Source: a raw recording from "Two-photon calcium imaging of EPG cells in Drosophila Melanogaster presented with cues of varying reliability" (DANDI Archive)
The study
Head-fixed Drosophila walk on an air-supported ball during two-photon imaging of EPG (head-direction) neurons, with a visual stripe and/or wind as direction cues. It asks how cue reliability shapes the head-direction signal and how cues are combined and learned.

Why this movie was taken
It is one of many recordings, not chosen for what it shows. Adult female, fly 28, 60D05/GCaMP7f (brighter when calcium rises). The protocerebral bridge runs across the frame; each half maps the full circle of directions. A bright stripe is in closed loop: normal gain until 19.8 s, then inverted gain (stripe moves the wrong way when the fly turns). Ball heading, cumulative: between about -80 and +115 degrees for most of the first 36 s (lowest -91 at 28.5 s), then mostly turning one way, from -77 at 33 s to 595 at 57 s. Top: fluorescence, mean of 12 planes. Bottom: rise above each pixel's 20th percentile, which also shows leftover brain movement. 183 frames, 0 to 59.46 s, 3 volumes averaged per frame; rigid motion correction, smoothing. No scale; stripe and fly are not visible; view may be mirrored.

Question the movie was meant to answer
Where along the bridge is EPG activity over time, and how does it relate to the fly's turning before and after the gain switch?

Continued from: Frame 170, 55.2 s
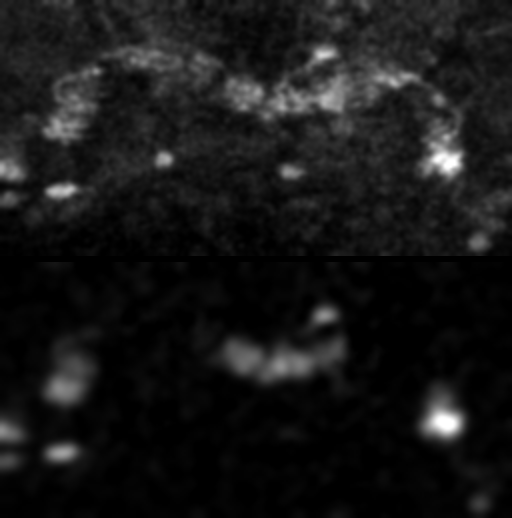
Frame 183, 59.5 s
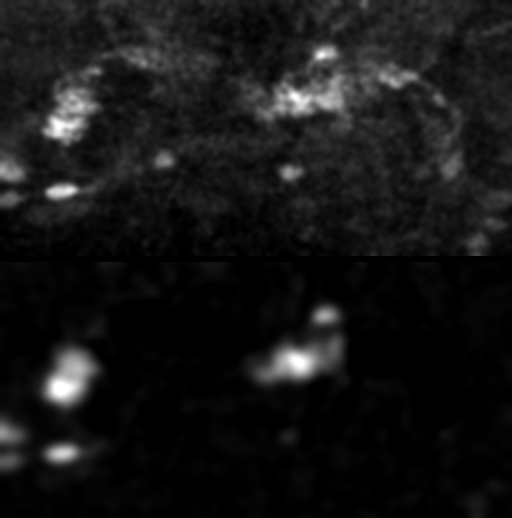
The EPG bump straddles the end of its map for about 2 s, then swings back across it, undoing the second wrap. From 55.5 to 56.5 s, calcium falls in the brighter half's outermost glomerulus while the old peaks persist, so the wrap stalls. By 57.2 to 57.5 s the outermost glomerulus brightens again and its neighbour joins as the old peaks dim. By 58.2 s it has nearly gone dark, and calcium is strong beside the midline and in the other half's outer glomeruli, where it then stays.

The fly turned back: heading falls from 595 degrees at 57.0 s to 533 at 58.5 s, and the bump moves back by almost the same angle, in the direction of negative turns under normal gain. The compass thus still follows self-motion, probably through PEN cells, nearly 40 s after the inversion. The compact peaks suggest that the attractor is intact.

From 33 s to 57 s the bump covered roughly 1.6 circuits against 1.9 turned, an overall undershoot that an opposing stripe could cause but does not prove.

The spots beside the opposite half dim by 57.5 s and recover with its outer glomeruli, further supporting heading tuning.

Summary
EPG neurons carry the fly's heading as one calcium bump on a ring, which appears once in each half of the bridge. In known models, PEN input moves the bump with turning, visual ring-neuron input ties it to the stripe, and local excitation with broad inhibition keeps it single. Here two peaks moved together throughout, fitting a map repeated in the same order, as reported before (PMC5440168).

Under normal gain the bump went back and forth with the fly's turns until about 10 s. It spread out from 11.4 to 13.1 s, re-formed at 13.4 s with a changed offset from heading, and held from 16 s while the fly turned little. As the fly turned positively around the gain switch, the bump swung away from 19.9 s, overshot, and came back as the fly turned back. It then rocked with small turns until 33 s. From then it moved mostly one way with the long positive turn, wrapping at 41.2-41.8 s and 54.2-55.2 s, pausing when the fly paused, with a sweep at 51.3-51.6 s larger than the turn. It crossed back at 57.5-58.2 s as the fly reversed. Compact peaks persisted late in the cue conflict, so the attractor did not visibly collapse.

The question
Largely yes. Bump position is clear: outer glomeruli of one half pair with middle-to-inner ones of the other (0.0, 48.0 s), and positions near the midline pair with the opposite outer glomeruli (37.2, 59.5 s). Heading, sampled every 1.5 s, shows the relation to turning. Before the switch, movement toward the midline in the brighter half went with positive turning (9 of 10 intervals with turns above 20 degrees). After it, the pairing was the same (15 of 17). A stripe-led compass should have reversed. In another fly of this dataset (fly 24) it did: bump and heading agreed before the switch, then moved oppositely from 21 to 42 s. So in this fly the compass followed self-motion, probably through PEN input, and the inverted stripe did not lead. The match in size was loose: bump movement was about 0.6 of the turn from 21 to 33 s, and about 1.6 circuits for 1.9 turns from 33 to 57 s. The stripe may still have held the bump back. PEN and ring neurons were not imaged, and the movie cannot show whether the fly relearned the stripe.

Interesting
1. The offset between bump and heading changed in jumps: around 12 s, at the switch (bump about 190 degrees, heading 82 by 21.0 s), and at 51 to 52.5 s (bump about 200, heading 84). The first left the offset closer to its starting value, so visual input may have reset the compass. High confidence in the mismatch for the first and last, less at the switch because heading is coarsely sampled; low confidence in the cause. Test with full heading and stripe traces and unaveraged volumes.

2. Isolated spots follow the bump slowly: one below the bridge is bright at 37.2 s, another below the outer end at 48.0 s, and others beside the opposite half at 59.5 s. Bump position averaged over 1 to 4 s explains 93% of the variance of the first and 72 to 83% of others measured, against 3% for a steady neighbouring spot. They are probably EPG somata or neurites with heading tuning and slow calcium. Moderate to high confidence in the tuning, low in cell identity. Test by tracing them in single planes, with a calcium-insensitive marker for focus.

3. The halves differ in brightness and width according to bump position, with similar patterns at 0.0 and 48.0 s. EPG number, expression or input may differ between glomeruli. Moderate confidence in the pattern, low in the cause. Test with a structural marker and imaging in more flies.

